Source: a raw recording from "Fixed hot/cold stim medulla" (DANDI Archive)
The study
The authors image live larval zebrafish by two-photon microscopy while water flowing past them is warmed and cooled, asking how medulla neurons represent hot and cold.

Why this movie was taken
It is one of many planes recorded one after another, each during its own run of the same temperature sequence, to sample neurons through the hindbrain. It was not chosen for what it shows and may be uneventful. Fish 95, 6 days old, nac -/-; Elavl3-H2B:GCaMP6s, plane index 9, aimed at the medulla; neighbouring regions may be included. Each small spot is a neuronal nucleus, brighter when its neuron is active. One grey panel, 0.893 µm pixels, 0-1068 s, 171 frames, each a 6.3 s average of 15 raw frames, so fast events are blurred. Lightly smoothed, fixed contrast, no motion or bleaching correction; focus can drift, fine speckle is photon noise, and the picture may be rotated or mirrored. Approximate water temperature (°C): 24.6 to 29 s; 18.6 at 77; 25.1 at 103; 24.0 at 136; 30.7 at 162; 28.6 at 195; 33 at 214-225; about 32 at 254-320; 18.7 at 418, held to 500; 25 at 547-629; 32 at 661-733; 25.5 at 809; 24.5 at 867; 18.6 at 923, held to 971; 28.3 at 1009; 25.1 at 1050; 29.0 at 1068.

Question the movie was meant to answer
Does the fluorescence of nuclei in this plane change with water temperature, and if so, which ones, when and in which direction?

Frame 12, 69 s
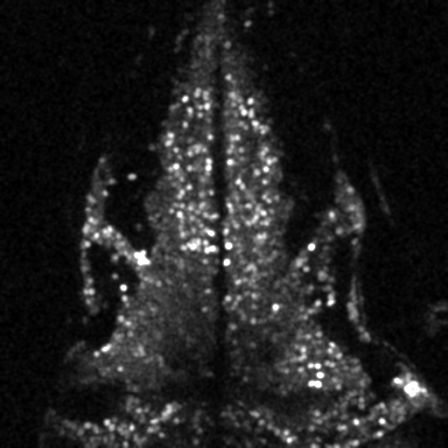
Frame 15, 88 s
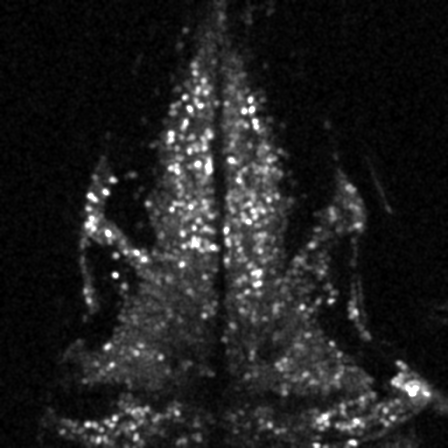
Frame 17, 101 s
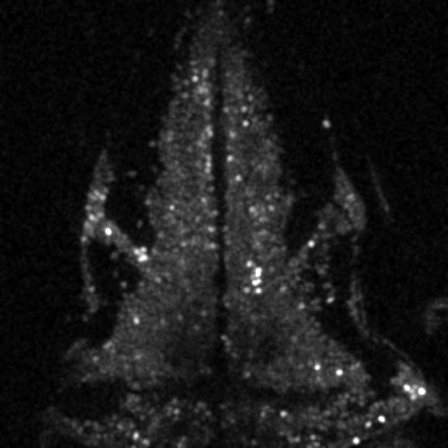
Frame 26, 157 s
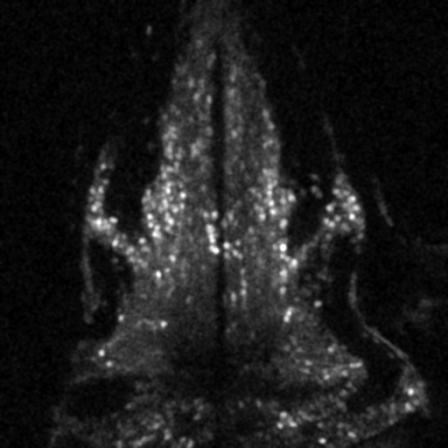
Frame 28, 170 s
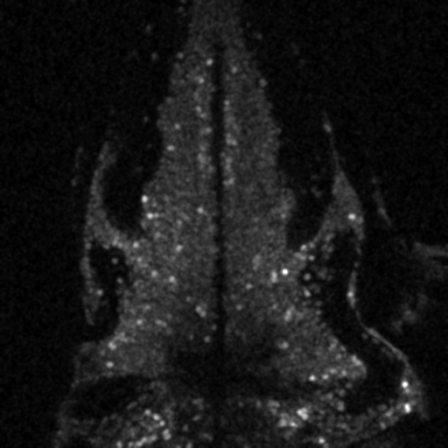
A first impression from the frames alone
Cold recruitment may need a drop of about 4-6 °C from the recently held temperature, not a fixed cold threshold. Frames and notes: the four cooling onsets form two matching pairs. From about 24.5 °C, the medulla brightens at roughly 21-19.6 °C (57-69 s) and 20.5-20 °C (905-911 s). From about 32 °C, it brightens near 26 °C both times (364 s and 798 s). Temperatures are interpolated from the listed points. Smaller coolings (30.7 to 28.6 °C; 28.5 to 25.1 °C) gave no broad response. Inference: neurons or their afferents adapt to the holding temperature and fire after a fixed relative drop, like a sliding set point with a dead band. The serious rival is tissue depth, which also follows temperature history and could bring cold-driven cells into view at similar moments. It is least likely at 57-69 and 905-911 s, when the nuclear pattern held.

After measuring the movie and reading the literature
Cool and cold switch on overlapping, different brainstem neurons
In one fish larva, cooling the water from 32 °C to about 25 °C and from 24.6 °C to about 20 °C brightened largely different brainstem neurons, so the responses do not look like one set of neurons resetting its trigger point, although the recording cannot separate temperature from cooling history completely.

What is untested comes first: starting temperature, cooling rate, end temperature and order were not varied separately, so the cause below is inferred, and the depth-matched result rests on four planes of one fish.

The first reader saw medulla neurons brighten near 20-21 °C when cooling began at 24.6 °C, but near 26 °C when it began at 32 °C, and proposed that they need a fixed drop from the temperature they have adapted to.

In this plane the four onsets are about right, one of them weak. Elsewhere the pairing repeats fully in 1 of 5 movies. Cooling from 24.6 °C gives a graded rise beginning after 1-2.5 °C in three other planes, although stricter thresholds put it near 20-21 °C, so 'onset' depends on the criterion. The focus also moves with temperature history, including in the two onsets thought stable, and the small coolings said to give no response were viewed at another depth.

I therefore compared nuclei at matched depth. Selecting nuclei from one cooling is unsafe: those chosen at cold peaks fit absolute temperature (R2 0.86 against 0.21 for drop), while those chosen near 25 °C in the fast cooling fit drop better (0.46 against 0.03). With neutral selection of 172-187 nuclei per plane, the two coolings to about 20 °C recruited matching sets (r 0.70-0.82), and so did the two to about 25 °C (0.74-0.80). Across temperatures the fast pair did not match (0.28 to -0.23), in 4 of 4 planes. Bootstrap intervals exclude zero, and coolings 3 and 4, adjacent in time, still differ. The difference survives at equal depth distance. Late in the cooling from 32 °C, at 18.6 °C, the pattern resembled the cold set more than the cool set in 4 of 4 planes, with narrow margins in two and slightly imperfect depth.

A sliding set point needs the same neurons to fire in both cases while silent at 24.6 °C. Only 2-11 nuclei per plane qualify, from a baseline of one or two frames. It fails as the main account; a minority is not excluded. Cool-selected nuclei respond more in the fast than the slow cooling, so rate or adaptation probably contributes.

Averaging blurs onsets by up to about 0.8 °C and merges neighbours, but does not make patterns that repeat by temperature. Residual depth error could contribute.

Staggered cold thresholds are known in mouse fibres, and mixed static and dynamic coding in cold-receptor models and flies. The dataset record reports no such result, and its paper was not found. What may be new is only this arrangement in the zebrafish medulla.

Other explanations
Rate sensitivity or leaky adaptation, in all or some of these neurons: about 20 %. For: cool-selected nuclei respond more in the fast than the slow cooling. Against as sole cause: fast and slow coolings to 25 °C recruit the same nuclei. For cold-selected nuclei a leaky reference fitted to a practically infinite time constant, that is, absolute temperature.
Sliding set point with a dead band, as proposed, as the main cause: about 7 %. It needs the same nuclei to fire in both regimes and be silent at 24.6 °C. Only 35, 19, 13 and 14 nuclei fire in all four coolings, and 11, 7, 2 and 4 of these are below threshold near 24.6 °C (of 172-187 per plane); that baseline is only one or two early frames.
Depth change alone: about 8 %. It shapes plane 9's onsets, but temperature separates the patterns at equal depth distance. The depth score is a proxy and sub-nuclear shifts remain possible.
Probe or calcium lag: delays the fast ramp to colder values, the wrong sign (inference).

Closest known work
Nearest: PMC5492152 (opened at passages): mouse cold-sensitive nerve fibres have widely differing threshold temperatures and differing static and dynamic responses. Same: staggered cold recruitment. Differs: peripheral fibres, mouse, no replicate-pattern test across starting temperatures in the passages read.
PMC4591370 (opened at passages): mammalian cold-receptor model with static temperature coding plus a dynamic, desensitising term and hysteresis; its list cites Fujita et al. 2013, titled as showing ambient temperature affects the TRPM8 threshold (not opened). Nearest to the proposed sliding set point.
PMC10624821 (opened at passages): fly second-order neurons range from absolute 'thermometer' cells to rate cells independent of baseline.
PMC13171105 (opened at passages): cold-selective spinal projection neurons in mouse; no starting-temperature test in those passages.
PMC12151342 (opened at passages): larval zebrafish thermal plaid at 25-28 °C; no medulla cooling thresholds in those passages.
Left as new: only the location, zebrafish medulla, and the same-fish replicate patterns.

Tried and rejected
Global contrast and mean brightness mix cold-active and warm-active nuclei, bursts and depth. Onset temperatures depend on threshold. Nuclei selected from one cooling favour that cooling, so the model comparison flips between absolute and drop; nuclei selected at 800-830 s fit neither (R2 at most 0.13). The full-data R2 of 0.92 v 0.21 and the 0.96-0.99 against 0.11-0.36 comparison at equal drop include or use the frames that selected the nuclei, so I do not rest the conclusion on them. Following the nuclei into the cold part of the fast cooling at strictly matched depth found no frames; the nearest-depth substitute and a search through neighbouring planes were run: only plane 5 reached the depth of plane 6 (anatomy r 0.974; cold 0.69, cool 0.56), other planes did not match. A tighter depth limit left no cooling-1 frame in plane 5. Positive control: same-temperature pairs correlate strongly with the same measure.

